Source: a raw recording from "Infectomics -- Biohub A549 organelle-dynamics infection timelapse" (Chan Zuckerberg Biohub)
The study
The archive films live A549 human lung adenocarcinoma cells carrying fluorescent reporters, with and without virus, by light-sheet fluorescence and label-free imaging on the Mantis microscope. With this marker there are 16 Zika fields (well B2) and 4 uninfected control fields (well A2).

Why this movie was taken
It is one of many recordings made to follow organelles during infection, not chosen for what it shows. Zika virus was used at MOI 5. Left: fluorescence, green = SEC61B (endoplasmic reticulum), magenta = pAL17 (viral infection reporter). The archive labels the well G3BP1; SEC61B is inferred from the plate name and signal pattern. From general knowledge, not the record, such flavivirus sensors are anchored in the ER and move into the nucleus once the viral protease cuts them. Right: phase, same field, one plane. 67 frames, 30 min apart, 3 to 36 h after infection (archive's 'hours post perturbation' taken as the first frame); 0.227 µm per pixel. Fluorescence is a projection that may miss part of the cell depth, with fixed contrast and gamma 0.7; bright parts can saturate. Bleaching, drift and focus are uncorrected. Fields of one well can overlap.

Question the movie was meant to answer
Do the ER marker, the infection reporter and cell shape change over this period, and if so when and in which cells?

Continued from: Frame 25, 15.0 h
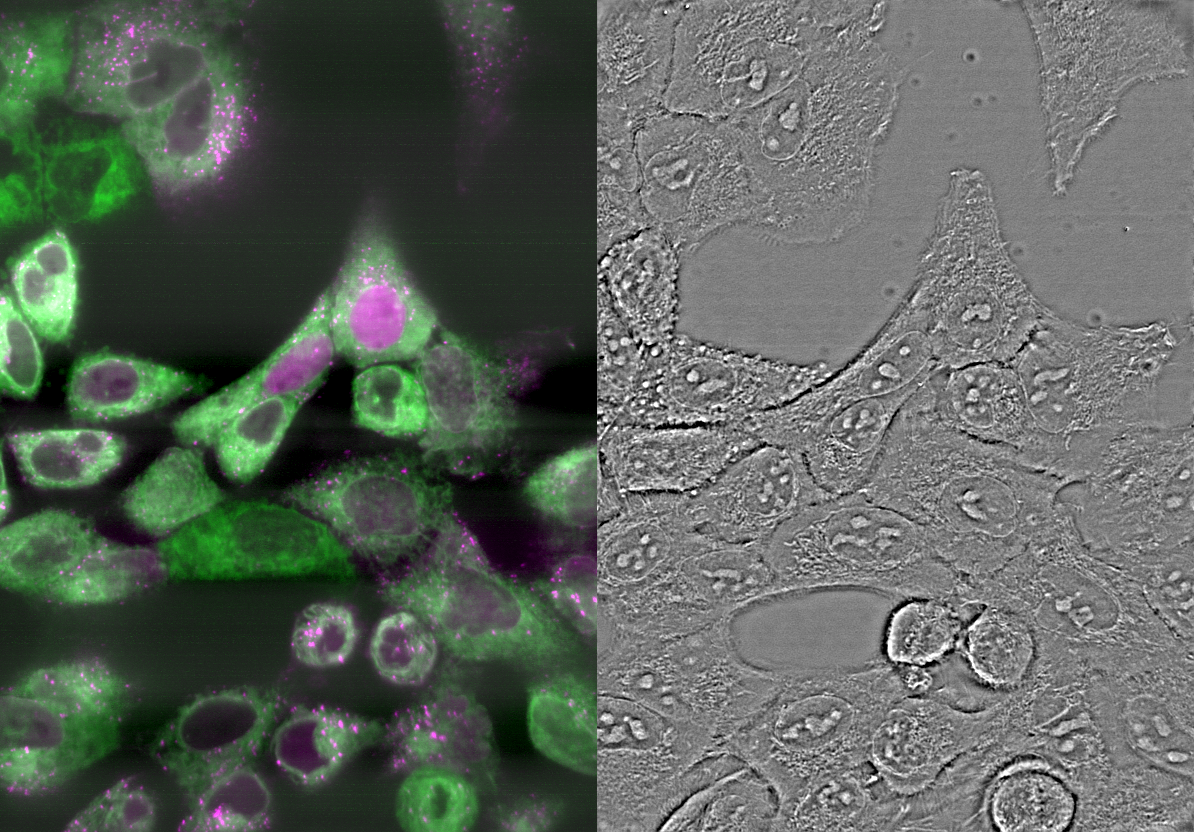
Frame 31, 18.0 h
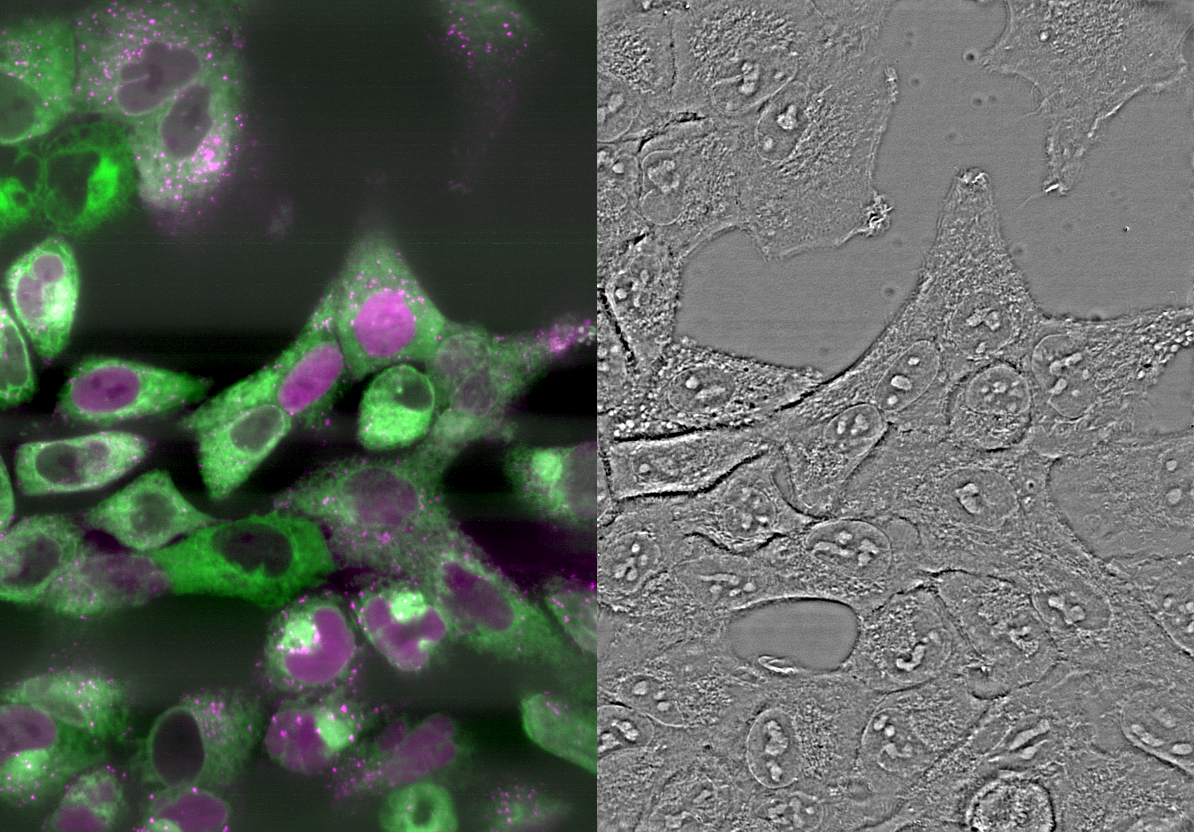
The first convincing viral remodelling of the ER is now under way, in dividing and non-dividing cells alike. The two round daughters re-formed pAL17-positive nuclei by 15.5 h and respread, and from about 16 h each built a compact SEC61B-rich mass that sits in a deep nuclear notch by 18.0 h. Below them, the daughter whose ER had gathered beside its nucleus at 15.0 h packed it into an equally tight mass by 15.5 to 16.0 h, soon after its own division. Matching changes in the sisters suggest their mother was already infected, although re-import and Golgi-centred crowding after mitosis could contribute.

Two cells that have not divided while in view do the same, which those alternatives cannot explain. A reporter-poor cell along the large gap condenses its ER beside its nucleus between 16.5 and 18.0 h, and a cell at the far field edge has a compact mass by 17.0 h. Zika concentrates ER into perinuclear compartments that hold its replication proteins and RNA (PMC10754076), so these masses probably have that role.

A spindle-shaped cell near the large gap gained nuclear pAL17 without a mass, whereas a compact cell beside the elongated pair, born at 9.5 h, concentrated ER without clear nuclear reporter, so the markers need not change together. A many-lobed nucleus, already lobed while dim, also fills with reporter. The SEC61B-rich cell stays round after four hours, perhaps mitotically arrested. Phase shows no clear lysis.

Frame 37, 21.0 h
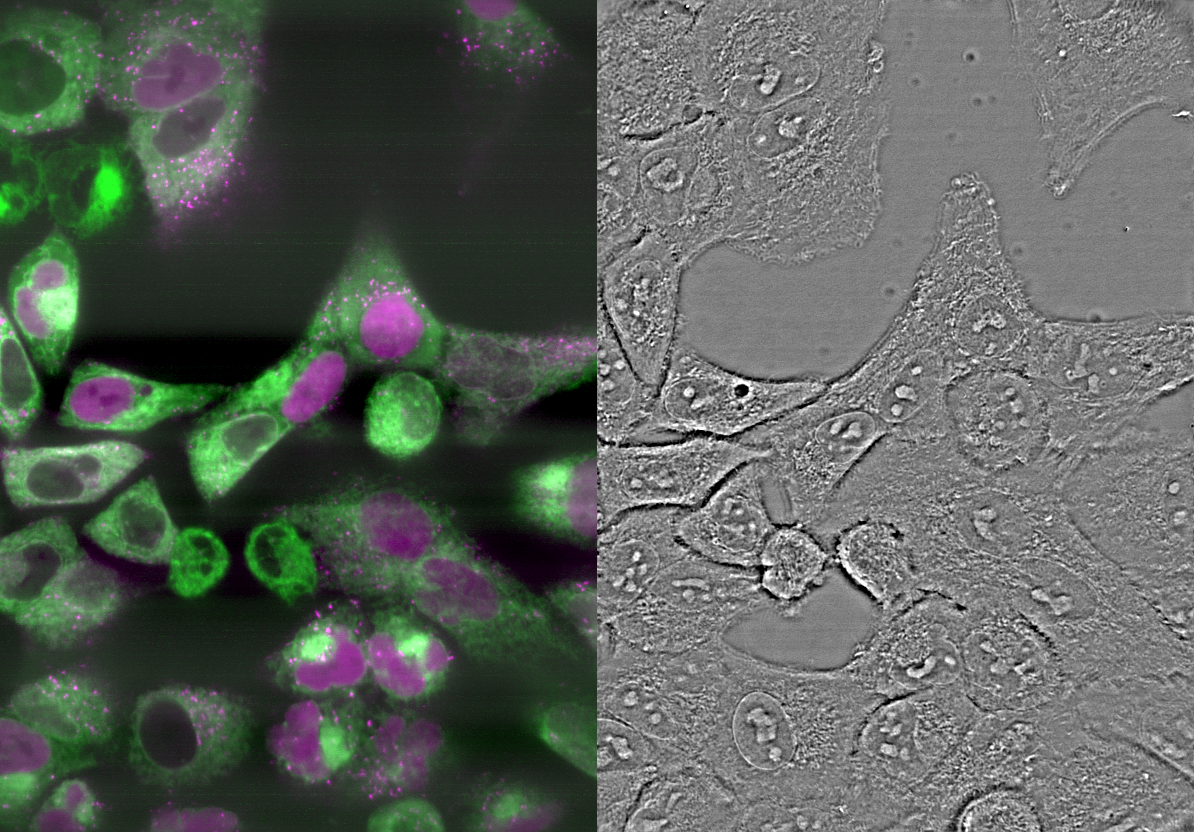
Viral-type remodelling is spreading to more cells while cells elsewhere still divide. The two sisters keep their SEC61B masses and deeply notched, pAL17-positive nuclei well after respreading. That persistence weakens the post-mitotic crowding alternative and favours replication membranes pressing on the nucleus. The compact edge cell beside the large gap, which has not divided since its mitosis ended around 10 h or earlier, packs ER along one side of its lobed, reporter-positive nucleus from about 18.5 h and into a rounded mass by 21.0 h. The far edge cell and the undivided reporter-poor cell keep the dense ER they already had.

Nuclear reporter also rises without a mass. In the large flat pair at the margin of the gap, the upper cell's nucleus was dim to 18.0 h and brightens by more than half by 21.0 h, without mitosis, while the adjoining nucleus stays dim. Sensor cleavage is the likeliest cause, since a focus change should affect both. A flat cell above the sisters gains more modestly.

A SEC61B-rich cell with almost no visible reporter divided promptly: ER strands entered its nuclear space at 19.5 h, it was round by 20.0 h, and two daughters had formed by 20.5 h. With so little sensor, its dim nuclear space cannot exclude infection. The pAL17-positive spindle cell gained a round, ER-excluding body beside its nucleus; it is dark in phase where nucleoli are bright, so it is probably a fluid-filled vacuole. The long-rounded cell is leaving the field, its fate unresolved; no lysis is evident.

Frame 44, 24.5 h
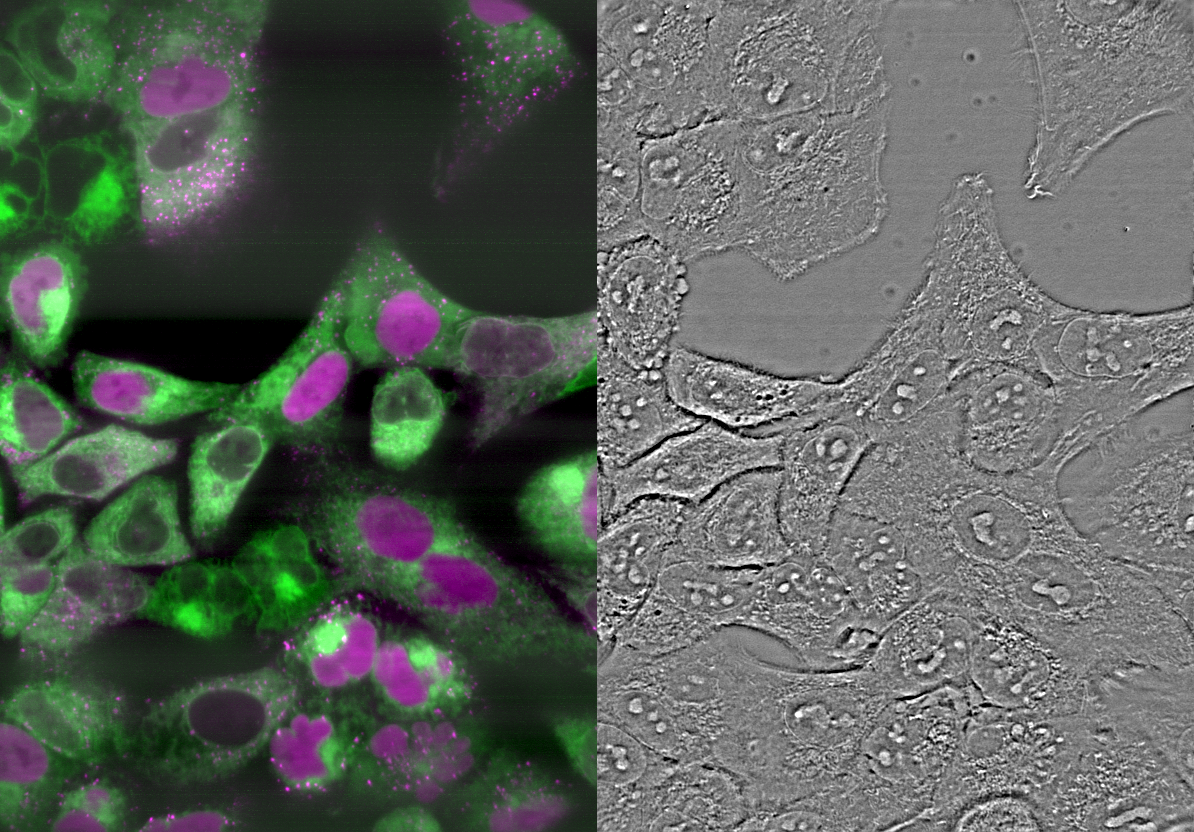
Viral-type remodelling now reaches more cells, in ER, reporter or both. The reporter-poor daughters respread, and by 22.5 to 23.0 h each had gathered its SEC61B-marked ER into a bright clump, leaving thin ER strands around several compartments. Those compartments contain nucleoli in phase, so they are lobes of a nucleus rather than vacuoles. This repeats the first sisters' sequence, but crowding after mitosis remains possible and almost no sensor is present to test infection.

Sensor cleavage is now the better reading in several cells that have not divided. The paired nuclei in the flat region above the first sisters gain pAL17 gradually without a compact mass, and re-import cannot explain the rise. The upper nucleus at the margin of the large gap has become strongly positive, roughly double its level at 16.5 h, while the adjoining cell keeps abundant cytoplasmic reporter around a dim nucleus. The compact cell by the elongated pair shows the reverse: its ER packs against one side of a folded nucleus that stays dim.

The pAL17-positive spindle cell lost its round vacuole between 22.0 and 23.0 h, then concentrated ER against its nucleus. The upper mass-bearing edge cell rounded and blebs strongly again from 22.5 h. Its intact crescent nucleus argues against mitosis, and since it also blebbed around 13 to 15 h and near 19 h, these bouts are contractile episodes rather than clear evidence of viral damage. No cell has lysed.

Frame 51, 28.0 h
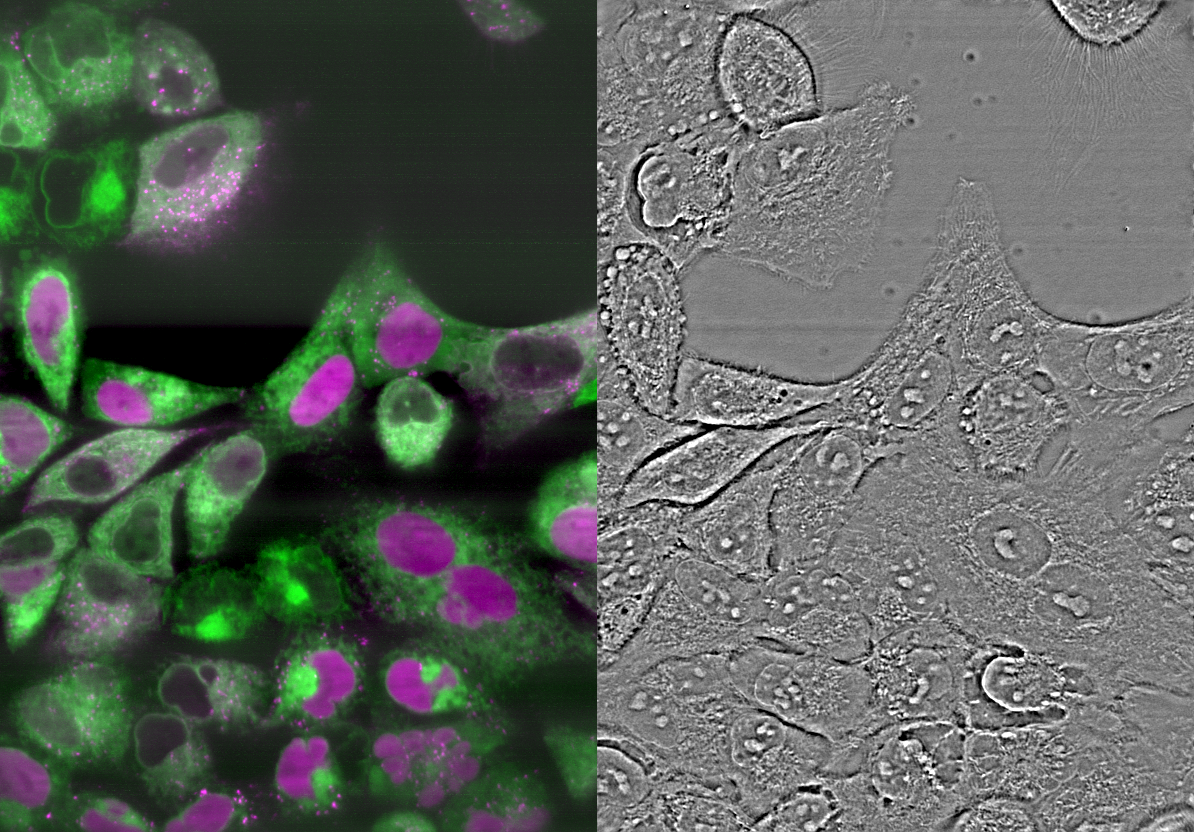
The cell cycle still turns while remodelled cells begin to deform. The large flat cell with a dim nucleus, left of the first mass-bearing sisters, rounded up at 25.5 to 26.0 h and was two cells by 26.5 h. By 28.0 h its daughters have ER-bounded nuclei that stay dim, one still smooth and one already with a separate small lobe. Division alone therefore need not give strong nuclear pAL17. This supports cleavage in the first sisters, although this cell's sensor level was lower.

Two strongly pAL17-positive cells facing each other across the large gap enter mitosis together. At 27.0 h, while both are still spread, their nuclear reporter disperses; both then contract, the near one around an irregular clear chromosome space and the far one onto a fan of retraction fibres, mostly out of view. High nuclear reporter has thus not blocked mitotic entry.

The first sisters keep their masses. Both have drawn in, leaving smooth clear spaces bounded by phase-bright rims beside them, and the undivided reporter-poor cell does the same around its dense clump. The sharply lobed compartment in that cell contains nucleoli, so it is the nucleus. Such retraction in three mass-bearing cells may be early cytopathic change. The upper edge cell has elongated instead and its mass has spread out, with its nucleus intact.

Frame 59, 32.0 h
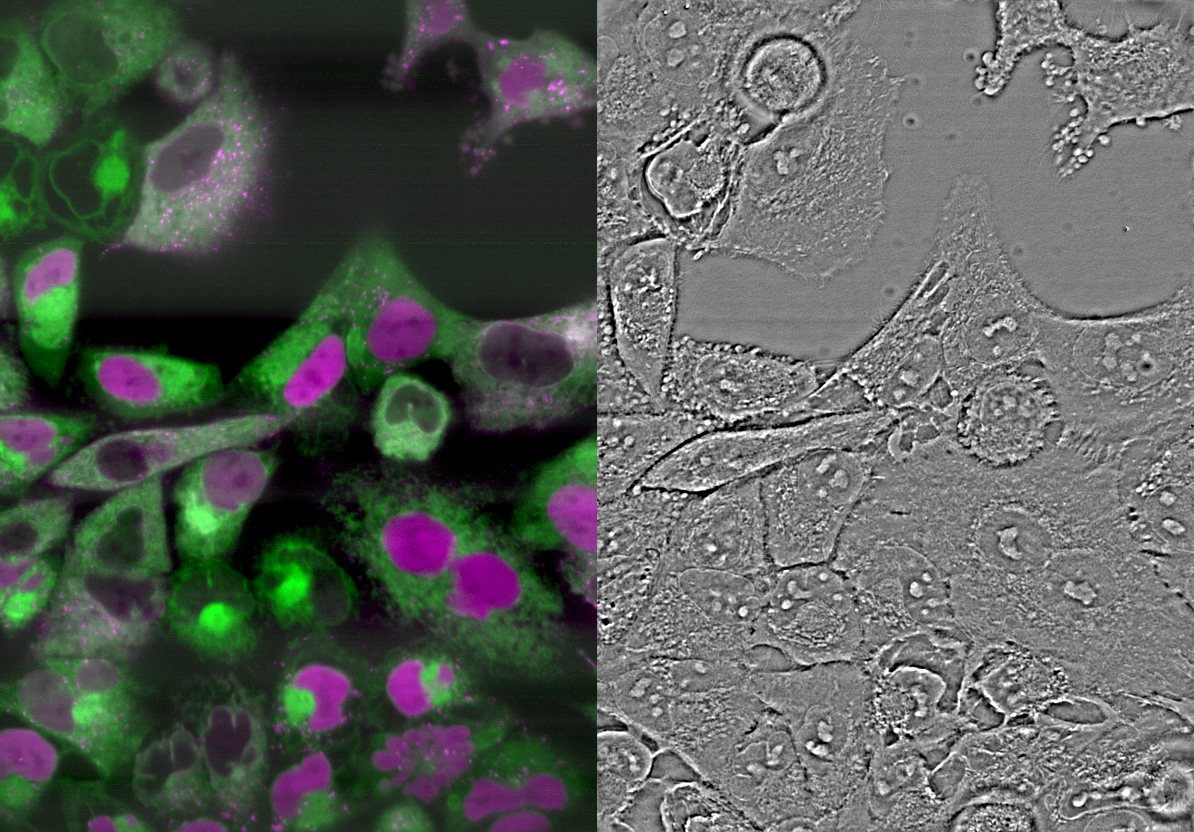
Infected-type ER remodelling is reaching cells long after division or without any. The moderate-reporter cell beside the long spindle cell, one of the daughters born at 9.5 h, packed its ER against one pole of its nucleus from about 29.5 h, while its nuclear pAL17 roughly doubled between 26 and 32 h. The pAL17-positive spindle cell near the large gap, which has not divided, keeps its ER packed against the nucleus. A flat cell at the lower left, also undivided, built a mass between its lobed nuclear compartments by 32.0 h as they gained reporter. Twenty hours of interphase, or no mitosis at all, makes post-mitotic crowding an unlikely cause; replication membranes are the likelier reading. The reporter-poor sisters' clumps rounded up and became denser.

The dim-nucleus daughters became deeply lobed between 28.5 and 29.5 h and more so afterwards, while SEC61B thinned around them, without a mass or clear pAL17 gain. The lobes hold nucleoli, so they are nuclear. Faulty envelope reassembly or stress is as plausible as infection.

The rounded cell across the gap divided: it was still round at 30.5 h, blebbed and split into two bodies at 31.0 h, and by 32.0 h two joined, pAL17-positive cells lay there. That is about four hours after its nuclear reporter dispersed. The rounded cell on the near side remains single after about five hours, suggesting mitotic arrest or early death.

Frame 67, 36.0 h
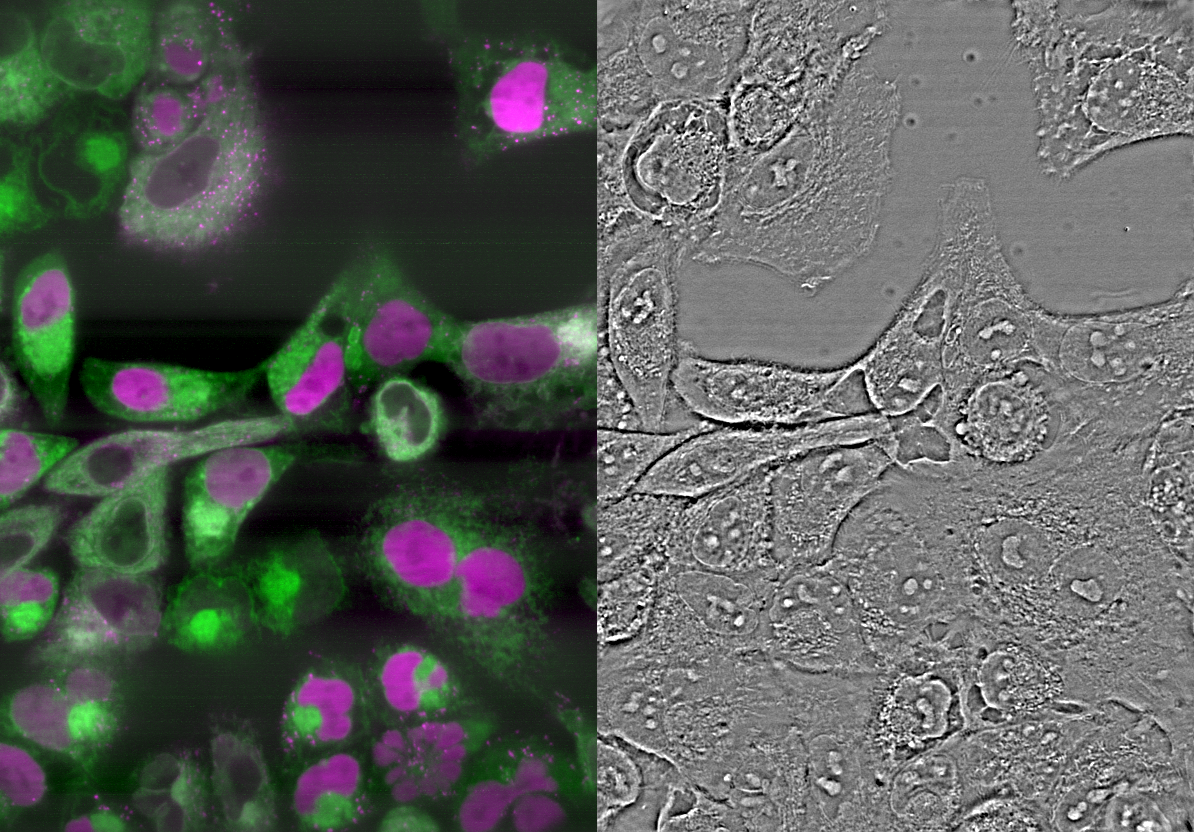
Zika-type remodelling reaches another cell long after its own division, while two late mitoses resolve. In the cell along the gap beside the reporter-positive pair, which was born in the first mitosis around 4 h and has not divided since, SEC61B and pAL17 concentrate against one side of the nucleus by 33.5 h. Its formerly dim nucleus then gains pAL17 through 36 h. Sensor cleavage by viral protease at a growing replication site is the likeliest reading, though flattening or focus could add to it.

The rounded cell on the gap's near side was delayed, not dying: it blebbed and elongated at 34.5 h, and two pAL17-positive nuclei had formed by 35.5 h, roughly seven and a half hours after its nuclear reporter dispersed. Across the gap, a daughter respread as its nuclear reporter rose sharply by 33.5 h and stayed high; re-import and cleavage may both contribute.

The first sisters keep their masses and notched nuclei, and they and the reporter-poor cell stay drawn in behind clear spaces. One dim-nucleus daughter has regained a nearly smooth nucleus, but the other remains divided into several lobes, and by 35 to 36 h a small ER focus sits beside each, perhaps the start of the same remodelling. A large flat cell keeps abundant cytoplasmic reporter around a dim nucleus, so infection or protease activity remains uneven, and no cell has clearly lysed.

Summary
Zika builds its replication sites from ER membrane, and its NS2B-NS3 protease should release the pAL17 sensor into the nucleus. From 3 to about 11 h these A549 cells mostly cycled normally: SEC61B-marked ER stayed a spread network, opened around chromosomes in mitosis and re-formed nuclear envelopes in daughters. Two elongated cells had nuclear reporter from the start, probably background, but from about 10 h their nuclei increasingly outshone a fading cytoplasm, as cleavage would predict.

A newly divided cell gathered ER beside a reporter-positive nucleus at 15 h. Two sisters born around 15 h built compact ER masses from about 16 h, pressed into notched, reporter-positive nuclei, and kept them to 36 h. Cells not seen to divide did the same by 17 to 18 h, one of them reporter-poor, so mitosis is not required. More nuclei became reporter-positive through 24.5 h, and further cells packed ER against the nucleus to 36 h. The masses are probably replication membranes. Division continued past 30 h, several mass-bearing cells contracted, and none clearly lysed.

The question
Largely answered for ER and reporter. Both change from about 15 h, asynchronously: the sisters, the cell below them, the reporter-poor gap cell and a field-edge cell lead by 15 to 18 h; the upper nucleus at the gap margin follows from 19 h and the flat paired nuclei rise to 24.5 h and beyond; a 9.5 h daughter and a cell along the gap change from about 28 to 36 h. A large flat cell by the gap keeps a dim nucleus throughout. Three uninfected fields on the same plate kept spread ER without compact masses, and their nuclei stayed mostly dim to 36 h, apart from some bright cells. That supports infection over light stress or reporter background, although these are few fields from one well and no virus was stained.

Shape is less informative. Most rounding was mitosis, and uninfected cells also bleb, stay round for hours and have lobed nuclei. Nuclear notching by ER masses and the late contraction of mass-bearing cells are the likelier viral effects.

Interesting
First, nuclear reporter and ER mass can separate. The flat paired nuclei and the gap-margin nucleus become strongly positive without a compact mass, whereas reporter-poor cells form dense masses with dim nuclei. Low sensor explains the latter; cell thickness or infection stage could explain the former. I am confident of the pattern, not the cause. Staining for NS3 and double-stranded RNA after filming, with a non-cleavable sensor, would test it.

Second, some sisters remodel almost together: the pair born at 15 h and the reporter-poor pair born at 20.5 h. They may inherit viral load or replication membranes. But the sisters born at 9.5 h diverge: one packs ER by 18 h with a dim nucleus, the other only near 30 h with rising nuclear reporter. Confidence in inheritance is low. Comparing sister timing with unrelated neighbours would test it.

Third, two strongly reporter-positive cells facing each other across the gap lost their nuclear boundary in the same half hour, at 27 h, and took about four and seven and a half hours to divide, against roughly one to two hours for most earlier mitoses that finished in view. Infection, or shared stress, may slow mitosis. The viral link is weak, because one earlier cell here stayed round for many hours, as did one in an uninfected field. Chromatin and tubulin imaging with control mitotic timing would test it.

